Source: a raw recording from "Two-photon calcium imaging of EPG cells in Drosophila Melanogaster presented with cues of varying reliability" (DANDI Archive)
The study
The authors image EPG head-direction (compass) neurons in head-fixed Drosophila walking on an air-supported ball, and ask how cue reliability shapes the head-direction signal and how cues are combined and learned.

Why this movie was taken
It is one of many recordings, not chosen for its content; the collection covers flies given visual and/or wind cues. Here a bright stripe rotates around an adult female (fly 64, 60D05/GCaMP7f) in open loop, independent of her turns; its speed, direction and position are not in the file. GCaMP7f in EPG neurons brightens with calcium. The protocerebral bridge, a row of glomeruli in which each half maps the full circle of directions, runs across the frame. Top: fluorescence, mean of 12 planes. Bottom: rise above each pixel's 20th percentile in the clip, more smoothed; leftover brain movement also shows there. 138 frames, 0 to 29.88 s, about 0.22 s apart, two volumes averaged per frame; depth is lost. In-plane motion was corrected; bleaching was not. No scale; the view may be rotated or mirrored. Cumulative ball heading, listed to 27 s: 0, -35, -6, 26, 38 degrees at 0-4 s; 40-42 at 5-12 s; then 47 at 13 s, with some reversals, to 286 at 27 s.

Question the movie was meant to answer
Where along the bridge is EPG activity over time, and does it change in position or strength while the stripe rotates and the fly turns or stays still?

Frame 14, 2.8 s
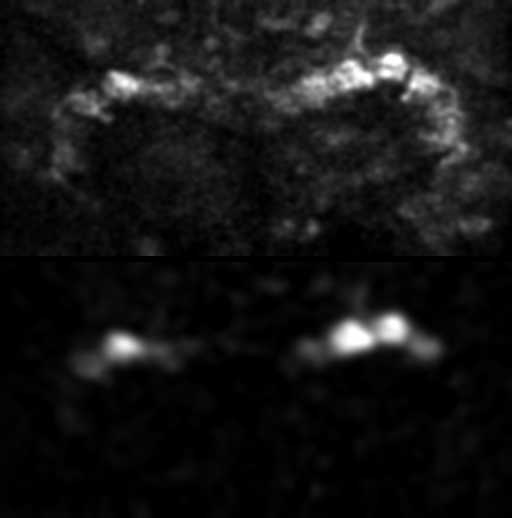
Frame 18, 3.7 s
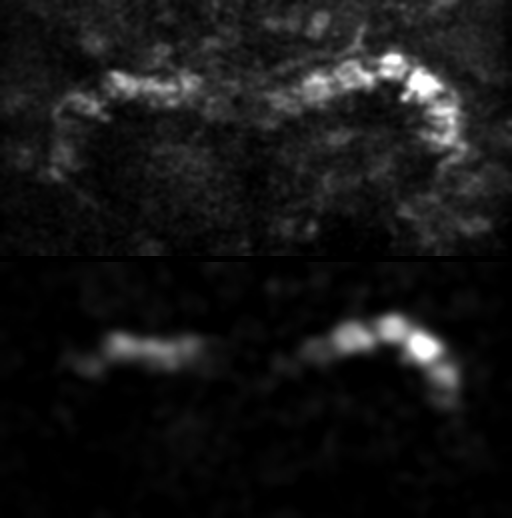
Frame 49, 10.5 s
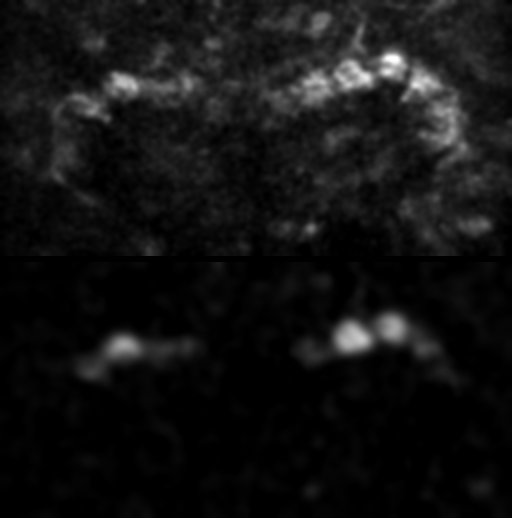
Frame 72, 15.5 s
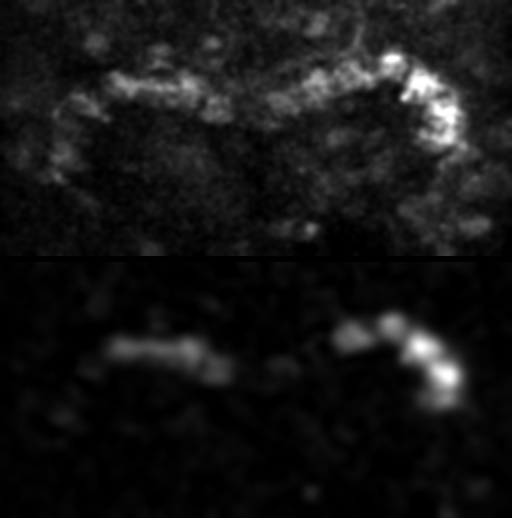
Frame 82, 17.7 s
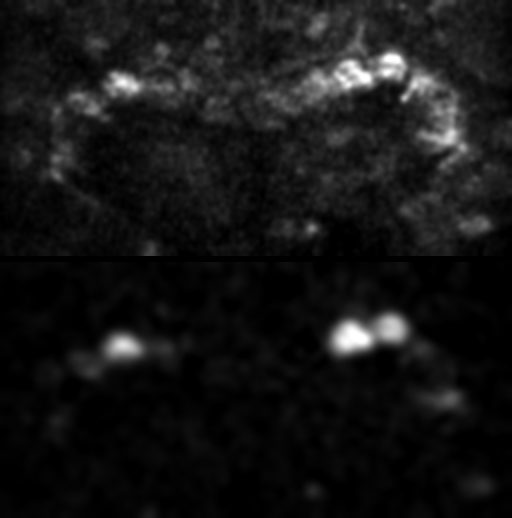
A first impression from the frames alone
EPGs well behind the bump reactivate at the same lap phase on every lap, sometimes overtaking the bump. Seen: the outer arm relights near 2.0, 5.9, 9.8, 13.5, 17.2, 21.2, 24.9 and 29.0 s, mostly after being dark or nearly dark. It is the brightest site in its half at 13.5 and 21.2 s. It is faint at 5.9 and 9.8 s, when heading is still, and strongest at 21.2 s, just after a 62-degree turn. Known: a ring attractor should suppress distant activity, and GCaMP decay cannot produce a rise from dark. Inference: at one stripe azimuth, perhaps behind the fly or in a display gap, visual inhibition may be weak or may permit two directions, so that self-motion or a second learned offset competes. My notes say the same arm stays dark in a slower recording of this fly, which argues against a fixed weak spot in the map. The background does not explain a competitor locked to lap phase.

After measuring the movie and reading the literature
Fly compass briefly lights a second spot each lap
In one fly, on 8 of 8 laps of a bright bar around it, the single spot of compass activity went dark at the same point of the lap, a distant part of the compass lit briefly, and the spot re-formed further on; why is untested.

What is missing comes first. The stripe's azimuth is not in the file, so the cause cannot be tested, and the fixed-phase second bump was found in one fly only. In three other flies with stripes of apparently the same speed it was not phase-specific (8 of 21, 2 of 4 and 0 of 2 double-bump frames in the window). A slow-stripe recording of the same fly has none, but that fly was standing still.

The fly's compass should hold one bump of activity. Here the bump follows a stripe round the bridge every 3.8 s. At one point of each lap it does not glide. The bump at the inner right glomeruli (R2/R3) collapses, the far end of the right arm lights together with the inner left glomeruli, and the bump re-forms at R4.

The first reader's observation holds. The arm rises on 8 of 8 laps, from dark on 7, and its counterpart in the other half peaks within one frame on 8 of 8. These distant sites share a heading by anatomy, so real EPG activity is the likely source; background, somata and registration show nothing. Twelve frames in 7 of 8 laps carry the same two bumps in both halves. 'Behind the bump' is loose: the site is about 135-180 degrees away.

The collapse recurs within 0.05 s while the fly turned about 290 degrees, and the second site stays put, so it is not path-integrated heading. Other silent glomeruli rise only 9-12%, so a general rebound does not fit. Larger turns go with stronger relighting (n=7), but the measure was chosen afterwards and other glomeruli correlate too, so I leave that unproven.

Could processing make it? The clip is the whole 30-s recording. Averaging 12 planes loses depth, but would not light both matching sites. Averaging two volumes could merge a fast sequence R3-R8-R4 into apparent coexistence. After removing decay the overlap persists on 8 of 8 laps, in two or more frames on 5 to 8. A sequence is less likely, not excluded. The baseline subtraction darkens troughs, but the upper panel shows the same rises.

The abrupt change falls at the same phase in fly 62 (8 of 8 laps), marginally in fly 65, not in fly 66. My reading, at 50%, is that visual drive weakens or becomes ambiguous at one azimuth. A display fault is a live rival; one panel was missing. Jumps between two stripes are known; one stripe at a fixed phase is what remains new. The source text read does not mention it; Extended Data Fig. 7 could not be seen.

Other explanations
Gap or wrap fault in the display (about 0.25; a stimulus version of the same idea). For: phase precision, and the same phase in fly 62. The Methods say the 360 deg panorama lacked one top-row panel on the fly's right; 30 deg at 95 deg/s lasts about 0.32 s. Against: if the stripe starts in front, that gap would fall near phase 0.25 or 0.75 of the recording, not 0.56; fly 66 is negative. Not excluded.

Sequential jump R3 -> R8 -> R4 rather than two bumps at once (about 0.25; can coexist with the above). For: R8 often leads R4 by a frame, and each frame averages two volumes. Against: decay-corrected overlap on 8 of 8 laps, lasting two or more frames on 5 to 8. Needs single volumes.

Second learned offset (about 0.12). For: fixed second site, about half a lap from its ordinary pass. Against: it should trail the bump all lap, and appears at one phase only.

Post-inhibitory rebound at R8/L2 (about 0.1). For: rise as the old bump ends. Against: the other silent sites rise only 9-12%, so a general rebound does not fit; a local one is not excluded.

Path-integrated heading competing with vision (about 0.04). Against: fixed site while heading accumulates about 290 deg, and present on both still laps.

Decay, z motion or brain movement (below 0.03). Decay cannot make a rise from dark; background, somata and shifts are unchanged.

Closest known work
- Nearest: PMC5306390 (Kakaria & de Bivort 2017, passages opened). Summarises Seelig & Jayaraman 2015: the bump picks one of two identical stripes and jumps between them; models a bump that slides or jumps as a stimulus moves. Same: competing sites and jumps. Left as new: one stripe, not two; a fixed lap phase; a distant site lit during the jump. Counted in one fly.
- PMC12321575 (Basnak 2025, opened in part): same data set and inhibitory ER input; single-bump fits, no account of second bumps in the text read.
- PMC5440168 (Turner-Evans 2017, passages opened): one EPG bump per bridge half, stripe arena with a skipped rear gap; no transient second bump in those passages.
- PMC11446847 (2024 connectome, passages opened): visual input to ER neurons includes ipsilateral direct and contralateral, putatively inhibitory, indirect pathways; a possible basis only.
- PMC12724720 (opened): no match for jump, two bumps or open loop.
- PMC5328262 (passage opened): landmark and motion model; nothing on a second bump in it.
- PMC9584540 (abstract only): attractors with several bumps, theoretical.
- Kim 2017 and Fisher/Kim 2019 on jumps and remapping are recalled, not opened.

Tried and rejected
- Phase-locked second bump shared by other flies: tested in a check and not supported (8 of 21, 2 of 4 and 0 of 2 two-bump frames in the window). Withdrawn.
- My earlier reading that fly 62's outer arm relights near 21.4-22, 25.1-25.9 and 29 s: weakened; its separate peaks are at 21.81 and 26.17 s (phase 0.18, 0.33), with another at 22.9 s (0.47) and none near 29 s.
- Turning as a specific driver: not shown.
- Competitor tracking integrated heading: rejected.
- General rebound: measured and not supported.
- Z motion, drift, saturation, repeated frames: rejected.
- Slow movie as a clean control: only partly usable; the fly stood still and the step comes at 0.9 lap, against 0.56 in the fast movie.
- Nine literature searches: no report of it.

